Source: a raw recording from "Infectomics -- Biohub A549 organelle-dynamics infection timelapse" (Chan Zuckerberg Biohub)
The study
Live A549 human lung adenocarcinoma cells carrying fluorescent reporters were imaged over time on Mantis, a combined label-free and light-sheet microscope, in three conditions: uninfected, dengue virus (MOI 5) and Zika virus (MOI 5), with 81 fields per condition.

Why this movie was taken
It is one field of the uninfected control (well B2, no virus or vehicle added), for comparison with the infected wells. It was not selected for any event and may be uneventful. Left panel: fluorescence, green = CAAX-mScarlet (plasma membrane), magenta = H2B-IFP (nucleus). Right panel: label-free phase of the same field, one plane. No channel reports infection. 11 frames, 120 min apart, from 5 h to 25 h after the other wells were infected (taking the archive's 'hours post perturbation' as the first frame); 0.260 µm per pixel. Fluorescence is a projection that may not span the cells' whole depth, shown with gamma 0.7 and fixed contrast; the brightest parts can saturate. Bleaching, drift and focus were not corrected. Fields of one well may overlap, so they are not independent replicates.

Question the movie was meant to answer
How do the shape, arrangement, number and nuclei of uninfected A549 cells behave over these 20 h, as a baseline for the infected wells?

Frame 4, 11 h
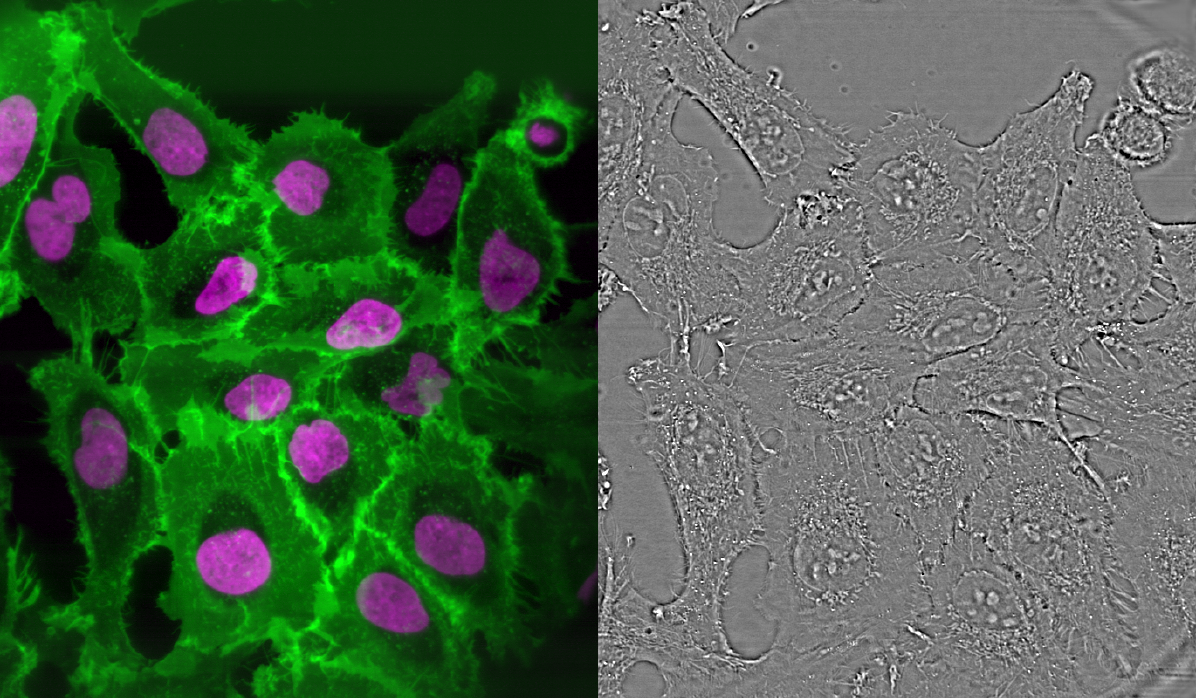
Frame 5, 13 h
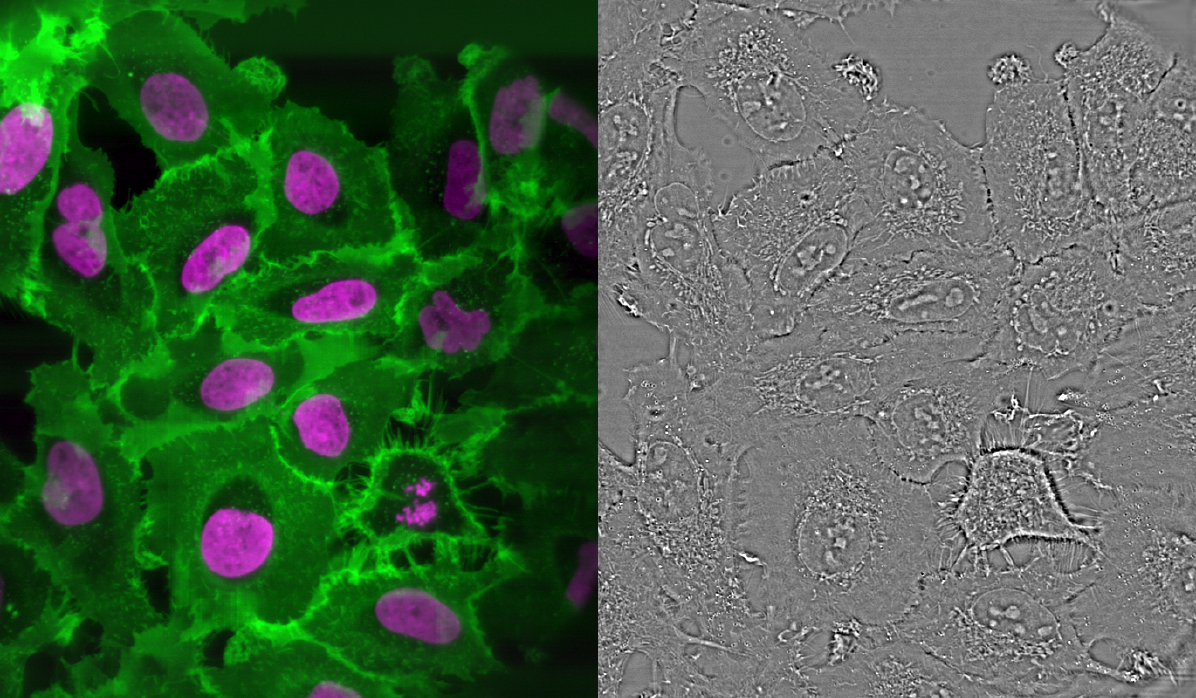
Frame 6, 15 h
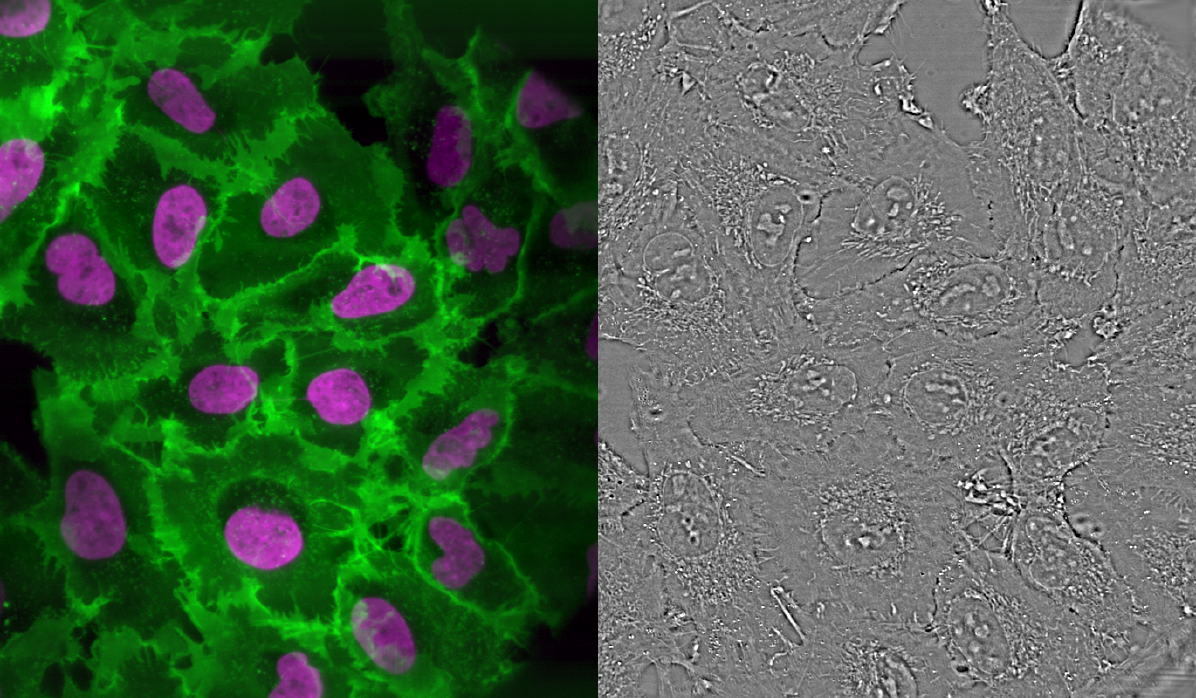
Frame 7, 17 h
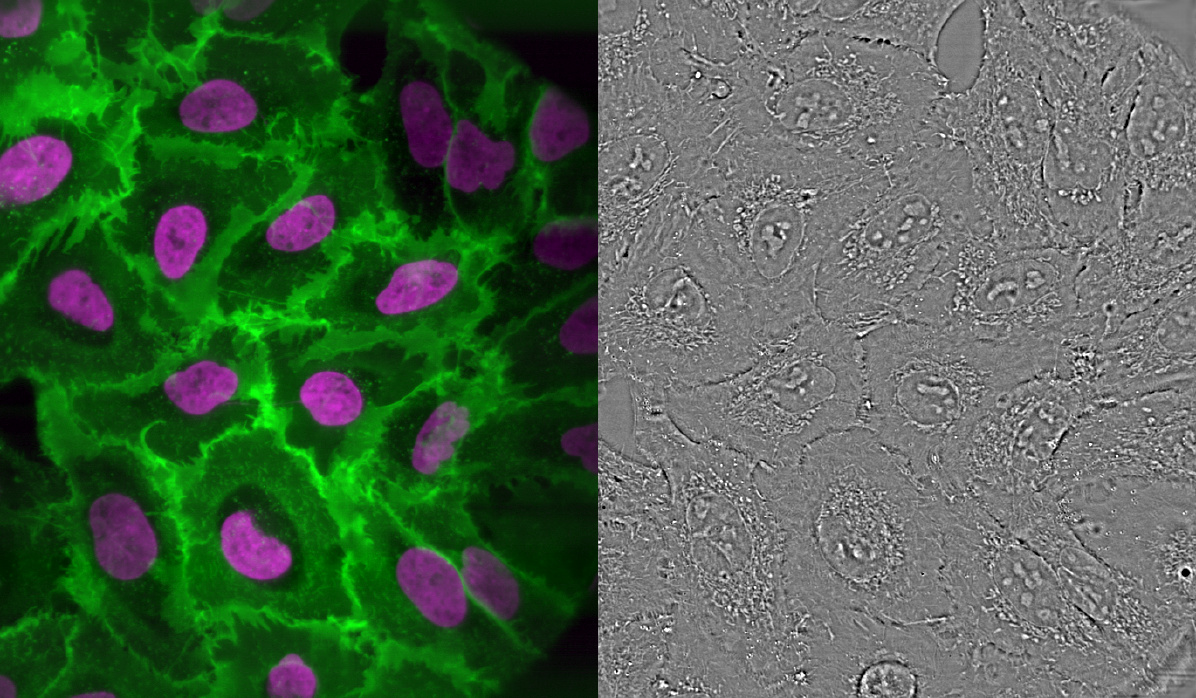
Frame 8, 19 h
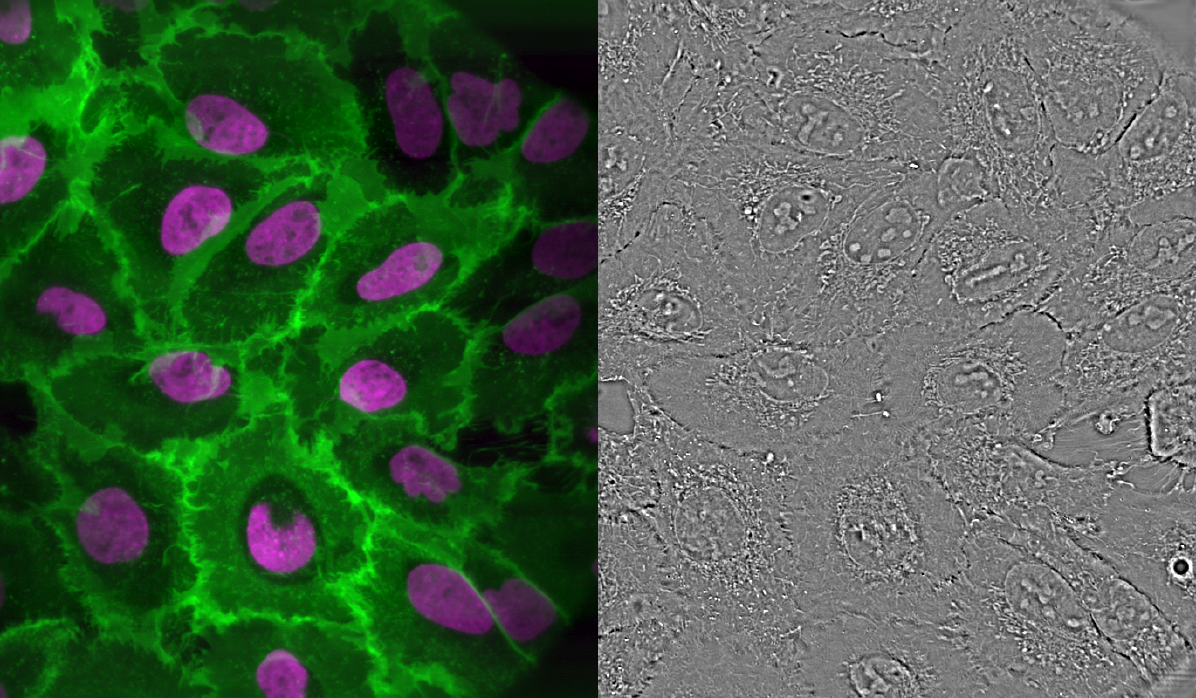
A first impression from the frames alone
A chromatin bridge survives at least 14 h and is drawn out to about 58 µm without visible snapping. Seen: an H2B thread links the sister nuclei from 11 h, lengthens from a few µm to about 30 µm at 19 h and about 58 µm at 25 h, and dims as it lengthens. The right sister's nucleus becomes teardrop-shaped toward the thread by 25 h, while both nuclei otherwise expand and smooth normally. Known: bridges in other human cells last hours and break under actomyosin force (PMC7347108). Inference: chromatin is stretched or fed out of the nucleus under migration load. The fraying, patchy signal from 21 h could also mean partial breaks, with remnants lying along the line.

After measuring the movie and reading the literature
Daughter nuclei stay tethered by chromatin for hours
In one dividing pair of uninfected lung cancer cells, a thin thread of chromatin kept joining the two daughter nuclei for at least 12 hours and was drawn out to about 45 µm, as chromosome bridges are already known to do; whether it was still whole two hours later, at 58 µm, could not be shown.

What failed comes first. The title's strongest claim, an unbroken thread for 14 h out to 58 µm, is not shown. At 25 h the middle of the line was no brighter than empty parallel lines (11.4 against 7.3±2.8; 3 of 14 as high) and 1 of 11 windows passed. Synthetic threads of plausible brightness were recovered by this mean 86% of the time but in only 29% of windows, so this weighs modestly against an evenly labelled thread without proving a break.

What is seen, in 1 of 1 followed pair: the mother divides between 7 and 9 h, and from 11 h an H2B line joins the sister nuclei. Their edges separate from 4.6 µm to 45.8 µm at 23 h and 59.0 µm at 25 h. From 17 to 23 h the line passes in 2/2, 3/3, 6/7 and 7/8 windows, and none of 18 empty lines per frame matches it. The supported claim is at least 12 h of visible connection, to about 45 µm.

The best reading is a spontaneous chromosome bridge drawn out by cell movement. No DNA or envelope marker tests this, and the force is inferred. The thread fades about ten-fold from 15 h while nuclei fade about 17%. Total signal shows no trend after 15 h but includes nuclear halo, and the middle alone falls. So stretching or histone loss is likelier than large-scale feeding of new chromatin, but conservation is not shown.

Could the projection have made it? It cannot easily create a line that ends on both moving nuclei frame after frame, but it can hide parts outside its depth, flatten the true length and break a continuous thread into patches. Frames 2 h apart could miss a snap. Display gamma was undone and membrane bleed-through (~1%) subtracted.

Elsewhere, 2 further fully visible threads were found in 6 movies. The second pair in this field shows stubs from 15 h with an ambiguous faint link. The pair in 006008 is seen from 9 to 23 h with a gap of only 6-18 µm. So 2 of 3 were seen over 12 h or more and 1 of 3 passed 40 µm. Two threads in infected fields are cut by the edge; two uninfected fields show none by eye. No rate, and no infection effect, follows.

Nearest paper: PMC7347108, which reports long-lived interphase bridges, much greater extension, rare breakage when short, and histone reporters failing on stretched bridges. PMC12528419 covers bridge-deformed nuclei. What remains is one spontaneous example in A549, useful as a caution that uninfected cells also show bridges.

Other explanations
1. Membrane or bleed-through without chromatin: about 0.03. Against: it survives CAAX subtraction and beats 18 of 18 empty lines in each of 4 frames. A membrane canal around the chromatin is not excluded.
2. Broken by 25 h (or at 21-23 h), leaving collinear stubs: about 0.5. For: the 25 h mean is not above empty lines; 1 of 7 and 1 of 8 windows fail at 21 and 23 h, and faint stretches sit beside the stubs. Against: 7/8 windows at 23 h, straight aligned stubs at 25 h, and weak power per window. The second pair is ambiguous too: 0/3 windows at 15 h, then weak links 3/3 and 2/3 at 17-19 h, so H2B gaps there cannot be read as breaks either.
3. New chromatin fed from the nuclei: about 0.3. For: total signal rose from 13 to 15-17 h and, corrected for bleaching, would be slightly up by 25 h. Against: no large rise while length grew ~4.5-fold after 15 h, and the middle x length fell.
4. Debris aligned by chance: about 0.03; it stays attached to both nuclei over repeated frames.
5. Bleaching explains the fading: no; about 17% in nuclei against about ten-fold in the thread, 15-25 h. Focus or depth loss could contribute, untested.

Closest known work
NEAREST: PMC7347108 (Umbreit et al., Science 2020), opened, passages read. SAME: interphase bridges with median lifetime ~10 h, lengthening with migration, non-uniform thinning, histone reporters compromised by stretching; hundreds of µm in motile cells; bridges in less motile lines almost never above 100 µm and rarely breaking before the next mitosis; those kept below ~50 µm break in <10%. DIFFERENT: induced bridges, GFP-BAF, quoted pattern data in RPE-1. Left as new: only a spontaneous case in A549 with H2B.
PMC12528419, opened, passages read: nuclei joined by intact bridges elongate along them under tension; cytokinesis, other cells.
PMC8505897, opened, passages read: some bridges persist into interphase; concludes many break in mitosis.
PMC2851613, not opened, abstract only: HeLa H2B-GFP time-lapse, chromatin bridges leading to micronuclei and buds.
No abstract returned by the A549 searches describes this in A549; that is a limited search.

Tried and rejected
A check: noise strips beside the thread included nuclear halo (control SD up to ~170); its z-scores and gaps, including frames where none passed, were discarded. A check: free least-cost null paths ran along nuclear halos (95th percentile up to ~111); by that null the thread was not separable at 21-25 h, but the null was contaminated. A check: clean parallel nulls, but hand-anchored paths favoured detection. A check removed that bias (chord from tip to tip only, equal search band for empty lines) and added synthetic threads; it agreed to 23 h and failed at 25 h. My earlier bleaching estimate of ~10% came from one nucleus; the field median gives 17% from 15 h. Not possible here: DNA or envelope stain, raw z-stacks, frames between 23 and 25 h. Other movies were screened by eye only.

